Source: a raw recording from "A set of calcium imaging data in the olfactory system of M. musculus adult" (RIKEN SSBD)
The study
In vivo two-photon GCaMP imaging of the adult mouse olfactory system (sensory neuron cell bodies, their axon terminals in glomeruli, and mitral/tufted cells), comparing activity during nasal airflow and during odors at several dilutions.

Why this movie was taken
It is one of a series giving amyl acetate/valeraldehyde mixtures under periodic or continuous airflow. Here the mixture is 'AAval' 1:100000 (from the file label; proportions unknown) with periodic airflow, one artificial sniff per 0.6 s (inferred). The signal is thought to come from mitral/tufted cell dendrites in glomeruli (inferred); the GCaMP variant is not recorded. Both panels show the same 509 x 24 µm strip, 0.66 µm per pixel. Top: gray fluorescence, gamma 0.8, lightly smoothed. Bottom: dF/F against the mean of 41-46 s, 4 µm blur; black no change, red +30%, yellow +80%, white +150% or more, blue -25%, cyan -50%. The 188 frames, 0.106 s apart, each average 3 scans and cover 41.0-60.8 s of a 315 s recording. Stimulus times are not recorded; the first of six presentations is inferred at about 48 s from other sampled trials in the series. No motion or bleaching correction, so movement or drift can mimic dF/F changes. No structure is labelled.

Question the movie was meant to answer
Does fluorescence in this strip change with the sniff cycle or around the inferred odor time, and if so where, when and in which direction?

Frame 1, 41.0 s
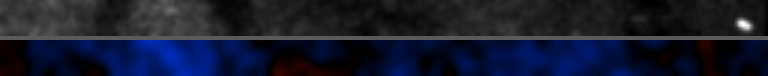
The strip probably crosses the glomerular layer of the olfactory bulb. In each glomerulus, axons of sensory neurons that share one odorant receptor release glutamate onto the apical tufts of mitral and tufted cells, while periglomerular and other local interneurons shape that drive. Depolarised tufts admit calcium, and GCaMP brightens with a lag. From other work, airflow alone can pace this circuit, at least partly because sensory neurons are mechanosensitive (PMC7378796), and inhibition helps reset the tufts between sniffs. Here artificial sniffs come about every 0.6 s, and a very dilute amyl acetate/valeraldehyde mixture should follow. The test is whether it adds calcium, suppresses it or alters the sniff rhythm, and in which glomeruli.

Before the inferred odor time, the tufts sit at or a little below their average calcium. Two brighter patches, one about 55 µm wide and the other cut off by the edge of the field, fit glomerular neuropil, and the darker gap between them fits a border. The complete patch is lowest, about 13% below its 41-46 s mean, perhaps near a trough between sniff-driven rises, though one frame cannot exclude noise or movement. The compact, very bright spot could be a calcium-loaded or overexpressing cell or autofluorescent debris; its brightness alone does not show activity.

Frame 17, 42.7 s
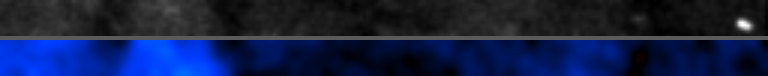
Before the inferred odor time, each artificial sniff probably drives the glomerular tufts, because calcium rises and falls at the airflow rate. The complete patch peaks at 41.2, 41.7 and 42.4 s, at about +20 to +27% averaged over the patch, and empties to about -25% at 41.5, 42.1 and now 42.7 s, one cycle per 0.6 s. The cut-off patch swings in step but less, about +13 to -21%. The dim mid-strip tissue joins with swings near 10% and peaks about 0.1 s after the complete patch, so it is driven more weakly and a little later.

Airflow probably excites sensory axons, which depolarise the tufts; calcium clearance, helped perhaps by local inhibition, then lowers the signal before the next sniff. In a recording of this same strip under continuous airflow the rhythm is absent, so it depends on the pulses. That comparison cannot separate calcium from axial tissue movement paced by the same pulses, and the bright spot's steady position argues only against large sideways shifts.

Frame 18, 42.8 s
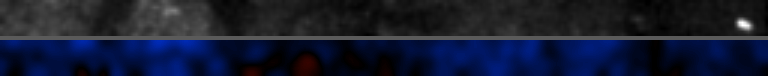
The tufts in the two bright patches start to refill with calcium at the beginning of the next sniff-driven rise. Within about 0.1 s, GCaMP climbs from -26% to -10% in the complete patch and from -21% to -6% in the cut-off one. Sensory axons have probably begun releasing glutamate again, depolarising the tufts faster than pumps and buffers remove calcium. A rise this fast is possible for a fast GCaMP, though the variant is unknown.

The mid-strip tissue has not turned yet and stays near -8%. In the previous cycles it also trailed the patches by about 0.1 s, so this looks like delayed recruitment rather than absence of drive. A delay between neighbouring domains weakens a field-wide brightness change, though it does not exclude axial movement. A small structure near the very bright spot fades slightly as the patches brighten, which could be refocusing, a cell in another phase or noise.

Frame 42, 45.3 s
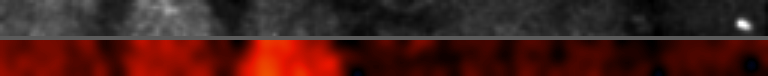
A third glomerulus-like domain, just beyond the gap beside the complete patch, has sharply raised its calcium. This dim tissue, about 60 µm wide, goes from about -9% at 45.1 s to about +29% on average at 45.3 s, near +40% in its brightest part, stopping at definite edges. Its tufts were probably recruited together, perhaps by a burst in external tufted cells. The peak coincides with that of the complete patch, but most earlier sniffs left this domain almost unmoved: it rose to about +12% at 42.9 s and stayed near -8% through the sniff at 44.7 s. Under continuous airflow the same domain also bursts, so a sniff is not required; the burst also precedes the inferred odor time. Its low baseline inflates dF/F.

The two bright patches cycle on at 0.6 s. At 44.7 s the complete patch makes its largest rise yet, about +34%, while the cut-off one reaches only +11%, so sniff-driven calcium varies separately in each glomerulus. Such glomerulus-specific timing weakens, but does not exclude, axial movement.

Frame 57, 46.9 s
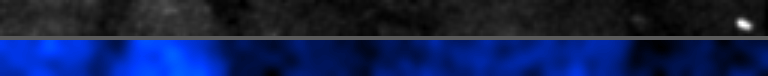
The third glomerulus-like domain fired only a brief burst: its calcium falls from about +29% at 45.3 s to its mean at 45.55 s and slightly below by 45.7 s. It falls together with the two bright patches, stays near -10% as they refill at 45.9 s, then makes small rises of about +5% at 46.2 and 46.7 s while they empty. The burst was thus in step with the complete patch and the small rises came later, so this domain has no fixed place in the sniff. That fits intrinsic bursting or changing local inhibition better than a constant delay in sensory drive.

The complete patch, in contrast, keeps to the airflow. It empties to about -24, -28 and -25% at 45.7, 46.3 and 46.9 s, one sniff apart, with peaks near +14 to +20% between; the cut-off patch follows with troughs near -20%. The tufts therefore clear their calcium about equally in every cycle. Nothing is sustained, so these remain sniff-linked or spontaneous fluctuations before the inferred odor, and airflow-paced axial movement is still possible.

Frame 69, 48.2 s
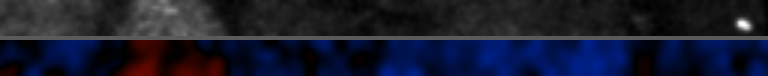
The glomerular tufts keep following the sniffs, and nothing yet stands out as an odor response, although the inferred onset has just been reached. The complete patch rises to about +17% at 47.1 s, empties to -26% at 47.5 s, rises to +25% at 47.7 s and empties again by 48.1 s. The cut-off patch follows with smaller peaks near +10%. By 48.2 s the complete patch is refilling again, ahead of the cut-off one.

The dim tissue beyond the third domain also joins each rise, reaching about +8% at 47.8 s and ending at a sharp edge; it is probably one or more weakly driven glomeruli. Its mid-strip part peaks about 0.1 s after the complete patch, consistent with slower recruitment.

The third domain stays near -7% through both rises, then brightens weakly, to about +7%, at 48.0 s as the patches fall. It may be released from inhibition then, but a rise this small, after a burst in step with the patch at 45.3 s, does not establish a regular late phase.

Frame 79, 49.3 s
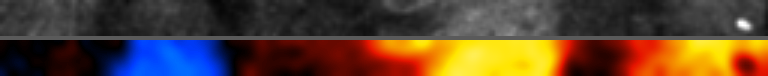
An odor response has probably begun, in three glomeruli. After one more ordinary sniff rise in the complete patch (+26% at 48.3 s), two previously dim domains load with calcium: one about 80 µm wide in mid-strip and one cut off at the end holding the very bright spot. Mid-strip goes from about +26% at 48.7 s to near +150% by 48.9 s; the end domain reaches about +119% at 49.05 s. The cut-off bright patch joins 0.1 s later and climbs to +37%, more than twice any earlier sniff peak. Their sensory neurons probably carry receptors sensitive enough for this dilute mixture. By 49.3 s mid-strip has fallen to +84%, the end domain to +66% and the cut-off patch to its mean. Sniffing probably deepens this dip, although a shallower one also occurs under continuous airflow, so the odor delivery itself may be pulsed.

The complete patch reaches only about +6% at 48.9 s, against +12 to +34% before, then empties to -27% as usual. Lateral inhibition could shrink this one peak, though sniff peaks already varied. Sharp edges and opposite changes make movement an unlikely main cause. The tissue between mid-strip and the end domain gains about 40%, perhaps partly light scattered from its neighbours.

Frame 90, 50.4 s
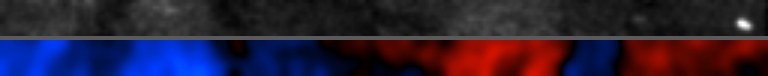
The odor-responsive glomeruli fire a second volley about 0.6 s after the first, then most of their response drains away. Mid-strip reloads from +84% at 49.3 s to about +150% at 49.6 s, falls to about +50% by 50.0 s, pauses there for one sniff and reaches +19% at 50.4 s. The end domain follows, from +122% to +9%. The cut-off patch makes a second enlarged rise, +35% at 49.6 s, but only an ordinary +16% at 50.1 s. Airflow has not stopped, because the complete patch still peaks at 50.1 s. Sensory drive has therefore probably weakened; as the response is similarly short under continuous airflow, a brief odor pulse is likelier than adaptation to sniffing.

The complete patch is back to a normal +16% at 49.6 s, so any lateral inhibition was brief and weak. Mid-strip loses nearly 40% of its fluorescence in 0.3 s, about as fast as the complete patch falls after each sniff, so the sniff swings are not too fast for this GCaMP.

A curved rim beside the mid-strip glomerulus brightens and fades with it. It bounds a darker space about 30 µm across, wide for a tufted cell body, so dendrites curving around unlabelled tissue may be likelier.

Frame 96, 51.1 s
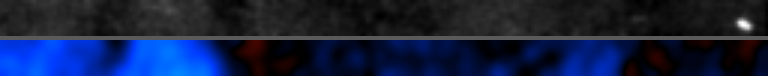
The odor-responsive glomeruli finish emptying their extra calcium and return to roughly their pre-odor level, about 2.4 s after the response began. Mid-strip falls from +19% at 50.4 s to +7% at 50.5 s, rises slightly to +13% at 50.85 s, then sinks to about -4% by 51.1 s. Sensory axons probably no longer release enough odor-driven glutamate to reload these tufts, leaving a small, delayed sniff-linked drive.

The complete patch runs a full sniff cycle, from -23% at 50.5 s to +17% at 50.7 s and -29% at 51.1 s. Its normal peak argues against lasting suppression. The cut-off patch, which had joined the odor response, peaks at only about +3%, against +10 to +15% before odor, while still emptying to -24%. Its tufts may have been left less excitable, or their sensory terminals may release less glutamate for a while; in a continuous-airflow recording of the same strip, with the mixture named in the opposite order, this patch also dips below baseline after its response.

The third domain is lowest, near -8%, just after this rise and recovers to its mean as the patches fall, a small change of uncertain meaning.

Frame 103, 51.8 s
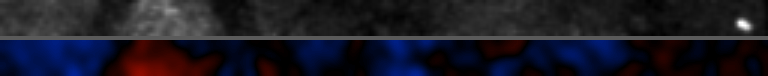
The bulb is back to airflow-paced activity, and the glomeruli that answered the odor take part in it weakly. The complete patch runs one full cycle, with GCaMP rising from -29% at 51.1 s to +16% at 51.3 s and falling to about -30% at 51.7 s, matching the 0.6 s sniff. The cut-off patch again peaks low, at +7%, so its sniff response is still smaller than before odor.

Mid-strip peaks at 51.4-51.5 s, at about +10%, and the end domain at about +7%, when the complete patch is already falling below its mean. By 51.7 s mid-strip is near -6%. This is its ordinary, slightly delayed sniff drive, the same size as before odor, rather than renewed odor drive. The third domain changes by only a few per cent.

By 51.8 s the complete patch has jumped to about +7% while the cut-off one is still at -8%. Separate timing favours local calcium. A rise of roughly 37 points in 0.1 s is fast, but the odor-driven rise was faster, so it does not by itself require movement.

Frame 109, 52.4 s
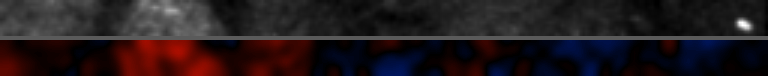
The third domain fires its strongest burst since 45.3 s. Its calcium starts rising with the complete patch at 51.9 s, but goes on to about +27% at 52.1 s, near +40% in its brightest part, while that patch falls from +21% to -12%. At 52.2 s it still holds about +14%, with both bright patches below -20%. This burst peaks about 0.2 s after the complete patch, whereas the one at 45.3 s coincided with it, so the timing within the sniff varies. Regenerative firing of external tufted cells is a good candidate: in slices they burst spontaneously at a few per second (PMC5776129). A similar burst preceded the odor, and this domain also bursts under continuous airflow, so a delayed odor response is unlikely.

The mid-strip glomerulus rises to about +10% at 52.0-52.1 s and returns to its mean by 52.2 s, its usual small sniff-linked drive.

Opposite changes in neighbouring domains favour local calcium over shared movement. The complete patch has begun its next sniff by 52.4 s, rising from -22% to about +14% in one frame.

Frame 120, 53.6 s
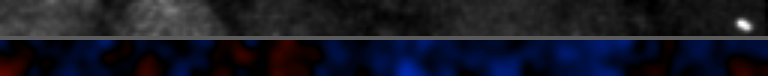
The glomeruli stay under airflow drive, each taking up calcium at its own point in the sniff. The complete patch leads, near +18% at 52.5 s and again at 53.1 s. Mid-strip is highest 0.1-0.2 s later, about +10% at 52.65 and 53.3 s, and the end domain about +6 to +8%. Their odor response has not returned. Slower sensory recruitment or local inhibition could delay their tufts. The cut-off patch keeps its small peaks, near +6%.

The third domain is lowest, about -11%, at 53.0 s as the complete patch begins to refill, then rises to about +10% at 53.3 s as both bright patches start to empty. No burst follows, so sniffs reach this domain weakly and variably.

At 52.9 s nearly the whole strip is low, with the complete patch at -27%, and again at 53.5 s, at -29%. These are the regular troughs, one sniff apart and no deeper than others. Synchronised calcium clearance fits, and axial movement paced by airflow remains possible. By 53.6 s the patches are back near their means.

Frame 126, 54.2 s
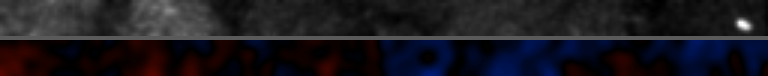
The glomeruli run one more complete airflow-driven cycle, with no renewed odor response. The complete patch's tufts load with calcium to about +19% at 53.7 s, 0.6 s after their last peak, then empty to about -26% by 54.1 s. The cut-off patch and mid-strip are highest one frame later, at only about +8% and +5%, so their slightly delayed drive continues as a small sniff-linked response.

The third domain hardly takes part. It slips from its mean at 53.6 s to about -11% at 54.0 s, falling with its neighbours, and returns to its mean by 54.2 s as they refill. This cycle therefore gives no sign of a late phase, nor of a burst.

Almost the whole strip is low at 54.0-54.1 s, while the centre of the very bright spot stays near its mean. If the spot is not saturated, this argues against a drop in illumination or detection, leaving synchronised calcium clearance or axial movement. The patches' return to slightly above their means by 54.2 s resembles the start of every earlier sniff.

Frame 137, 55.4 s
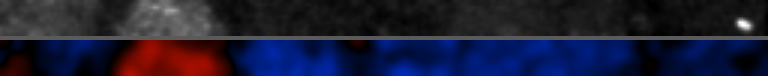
The complete patch's tufts again start a sniff-driven rise ahead of the others. At 55.4 s their calcium stands near +16%, while the cut-off patch is just below its mean and the third and mid-strip domains are still near -10%. In earlier cycles too, mid-strip has trailed by about 0.1 s, so this is the usual order seen at a moment that separates it clearly. The sharp edges favour local calcium over shared movement.

The preceding cycles are regular in time but not in size. The complete patch reaches only about +15% at 54.3 s and +13% at 55.0 s, with mid-strip near +5% just after each. Its troughs, -26% at 54.7 s and -25% at 55.3 s, are ordinary. Sensory drive seems to vary from sniff to sniff more than the emptying that follows.

The third domain is lowest, about -13%, at 54.8 s, after the patches have begun refilling, returns to its mean at 55.1 s and falls again with them. It shows no late burst. No odor response returns.

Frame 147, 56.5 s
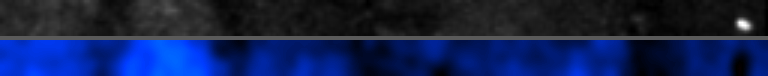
The glomeruli complete two more airflow-driven cycles, and the rise seen at 55.4 s again proves to be a lead: other tufts join about 0.1 s later. The complete patch peaks near +28% at 55.5 s, one of its larger rises, and by 55.6 s it is already falling while the cut-off patch is at about +5% and mid-strip at +3%. The order repeats next cycle, with the complete patch near +16% at 56.1 s and mid-strip highest, about +4%, at 56.25 s. Slower sensory recruitment or local inhibition probably sets this lag.

The third domain stays near -10% through both rises, reaching about +2% only at 55.7 s as the patches empty. It shows no comparable recovery in the second cycle, so it is only loosely tied to the sniff.

The complete patch's troughs at 55.8 and 56.5 s, -24% and -27%, are one sniff apart and of the usual depth. Almost the whole strip is low at the same times, which fits synchronised clearance, with airflow-paced axial movement still possible. No odor response returns.

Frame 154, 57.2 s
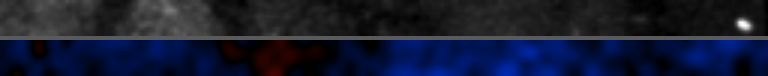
The third domain fires another burst while its neighbours empty. Its calcium is near -12% at 56.7 s, as the complete patch peaks at about +29%. It rises to about +16% on average at 57.0 s, near +30% in its brightest part, when both bright patches have already fallen well below their means. It still holds about +10% at 57.1 s, with the complete patch at -29%, then fades to near its mean.

This burst, weaker than those at 45.3 and 52.1 s, trails the complete patch by about 0.3 s, half a sniff; the earlier two trailed it by none and by 0.2 s. Bursts this irregular in size and timing suggest intrinsic firing of external tufted cells, or variable local inhibition, more than a fixed late sensory drive. Opposite changes across a sharp border make shared movement a poor explanation.

The complete patch gains about 55 points in 0.2 s from its trough at 56.5 s, one of its larger sniff-driven rises. The mid-strip and end domains do not clearly exceed their means, so no odor response returns.

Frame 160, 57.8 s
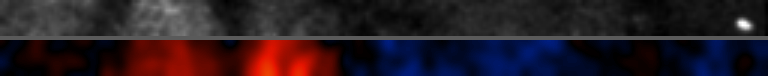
The third domain fires again, and this time outlasts the trough in its neighbours. Its calcium is slightly below its mean at 57.4-57.5 s, then reaches about +11% at 57.6 s, one sniff after the 57.0 s burst. It keeps about +7% at 57.7 s while both bright patches remain near -20%, and at 57.8 s climbs to about +20%, near +40% locally, as the complete patch returns to +14%. This is smaller on average than its bursts at 45.3 and 52.1 s. Two rises only 0.2 s apart show that the domain does not fire once per sniff. The new sniff may be adding drive before its tufts have cleared their calcium, or external tufted cells may be bursting on their own rhythm.

The complete patch makes a small rise, +11% at 57.3 s, then empties to -28% at 57.6 s. A dim domain about 40 µm wide, bordering the end domain, reaches about +10% at 57.4 s as in most earlier sniffs; it is probably a separate glomerulus, or part of one. No response comparable to the odor response returns.

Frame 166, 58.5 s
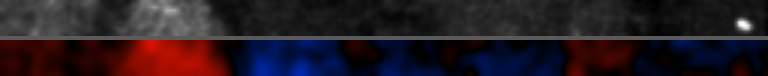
The third domain's run of bursts ends. Its calcium drains from about +20% at 57.8 s through +16% and +8% to its mean by 58.15 s, then to about -9% at 58.4 s. No burst appears around 58.2 s, one sniff after the 57.6 s rise. The fall begins while the complete patch is still climbing to +17% at 57.9 s, so the new sniff did not sustain the response I suspected it was boosting. Stored calcium is probably being cleared as the intrinsic burst stops or local inhibition grows.

The complete patch completes another ordinary sniff cycle, emptying to -28% at 58.3 s and reaching +21% at 58.5 s. The trough is no deeper than those of the last several seconds, so the airflow drive is steady. Nearly the whole strip is low with it, while the centre of the bright spot changes little.

The narrow domain bordering the end domain rises to about +6% at 58.0 and 58.5 s, a little ahead of mid-strip, supporting a separate, weakly sniff-driven glomerulus. The mid-strip glomerulus stays near or below its mean, with no odor-like response.

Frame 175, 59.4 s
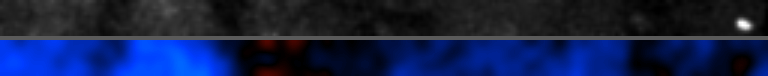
The glomeruli complete another airflow-driven cycle, with calcium moving from the leading patch to its later neighbours. The complete patch's tufts empty to about -25% at 58.9 s, refill to +14% by 59.0 s while most of the dim tissue is still near -10%, peak at +16% at 59.1 s and empty to -27% at 59.4 s. The third and mid-strip domains are highest at 59.2 s, at only about +3 to +5%, as the complete patch is already falling.

The third domain stays near its mean at 59.4 s while both bright patches are deeply low. It is only weakly coupled to this sniff and fires no burst. That sparing argues against a uniform loss of signal, though airflow-paced axial movement elsewhere is not excluded.

The narrow domain bordering the end domain reaches about +12% at 58.6 s, just after the complete patch, empties to -14% and returns to +2% at 59.1 s. It follows every sniff, like the patches, but with a peak that varies in size. No odor response returns.

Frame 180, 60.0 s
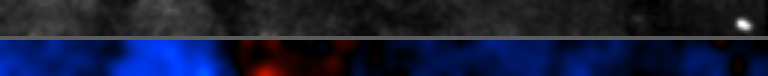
The third domain stirs only weakly and locally, with no full burst. Its average calcium rises to about +4% at 59.5 s while both bright patches are still low, returns to its mean at 59.7 s as they peak, and reaches about +9% at 59.85 s, only 0.1 s after that peak. Most of this comes from a small edge region that climbs to about +25%, perhaps a cell or dense tuft branch with stronger drive. Two small rises about 0.3 s apart fit intrinsic firing in external tufted cells more readily than a fixed delay behind the sniff, although inhibition coinciding with the complete patch's peak could also separate them.

The complete patch makes one of its smallest rises, about +8% at 59.7 s, and falls to -22% by 60.0 s, so this sniff drove its tufts weakly although the airflow rhythm kept its period. The narrow domain bordering the end domain joins weakly, near +6%, while mid-strip stays just below its mean. No odor response returns.

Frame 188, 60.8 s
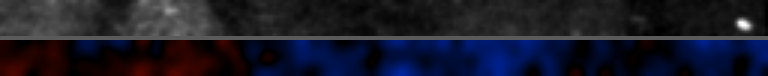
The glomeruli end the movie in the airflow-paced state they held before odor, passing one more sniff from early to late domains. The complete patch's tufts empty to about -30% at 60.1 s, then refill to about +20% by 60.3 s. The narrow domain bordering the end domain is highest at 60.4 s, about +11%, with the cut-off patch near +9%; mid-strip reaches about +4% at 60.4-60.5 s as the complete patch falls. Slower sensory recruitment or local inhibition probably sets this lag.

The third domain stays near -5 to -10% through this rise and fires no burst. By 60.7 s nearly the whole strip is low, and the patches regain their means one frame later, as at the start of earlier sniffs.

No odor response returned after about 51 s. Within this window, odor clearly loaded the mid-strip and end domains and, more modestly, the cut-off patch, while sniff-linked calcium continued throughout. Most domains average about 5% below their 41-46 s level in the last few seconds, a slow decline that fits mild bleaching or drift.

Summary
Sensory axons probably drive mitral/tufted dendrites in each glomerulus, and GCaMP reports the resulting calcium with a lag. From 41 s, two bright glomerulus-like patches load and empty every 0.60 s, matching the artificial sniff. The complete patch leads, with peaks mostly +10 to +30% and steady troughs of -23 to -30%. Dim mid-strip tissue and a narrow domain beside the end domain follow weakly, about 0.05-0.1 s later. A third domain beside the complete patch barely follows the sniff and fires irregular bursts (45.3, 52.1, 57.0, 57.6-57.8 s).

At 48.7 s two dim domains, mid-strip and at the end with the very bright spot, load together, and the cut-off bright patch joins at 48.8 s. They reach about +150, +119 and +37% by 49.05 s, repeat at 49.6 s and return to roughly their pre-odor level by 51.1 s. This is probably odor-driven glutamate release superimposed on sniffing. The complete patch makes one unusually small rise at 48.9 s, then resumes cycling. From then to 60.8 s the airflow rhythm continues without a second odor-like response.

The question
Yes for the fluorescence changes, with their causes less certain. Fluorescence follows the sniff, most strongly in the complete patch, low at 42.7 and 46.9 s and high at 48.3 and 58.5 s. The depth is steady through the movie, and the rhythm is absent in recordings of the same strip under continuous airflow. Around the inferred odor time, the mid-strip, end and cut-off domains rise sharply (48.7-49.6 s) and decay by 51.1 s; 48.2 s shows them still low. The same three respond in all three companion recordings, including both with continuous airflow, so this rise does not need sniff pulses. Only the complete patch shows a possible decrease, for one peak. Localisation and sharp borders favour calcium for the odor-time rise. Sideways movement with the sniff is negligible, and sniff falls are no faster than the decay of the odor response; axial movement paced by airflow is not excluded. Stimulus times were not recorded.

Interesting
1. The strongest sniff-following glomerulus was not visibly excited at odor time, the strongest responders followed sniffs weakly, and the cut-off patch did both. Airflow and odor sensitivity may be separate properties of receptor types. The dissociation is fairly clear here, but its cause is uncertain. Compare odorless airflow, several concentrations and axon-terminal imaging across many glomeruli.

2. The third domain bursts irregularly, in step with the complete patch or up to 0.3 s later, and also under continuous airflow. Spontaneous bursting of external tufted cells, known from slices (PMC5776129), or variable inhibition could explain it. I am fairly confident the bursts are local calcium that needs no sniff pulses, less so about mechanism. Faster imaging with cell-type-specific GCaMP and local block of inhibition would test this.

3. The complete patch's sniff peak shrank as the others responded, which could be brief lateral inhibition. Its peaks are also small (about +10 to +13%) during the response in the other periodic-airflow recording, but small peaks occur there before odor too, so confidence is low. In other work, strong lateral inhibition between glomeruli is scarce (PMC6367436). Align all six presentations to valve times, motion-correct using a calcium-insensitive fluorophore, and block GABA receptors locally.

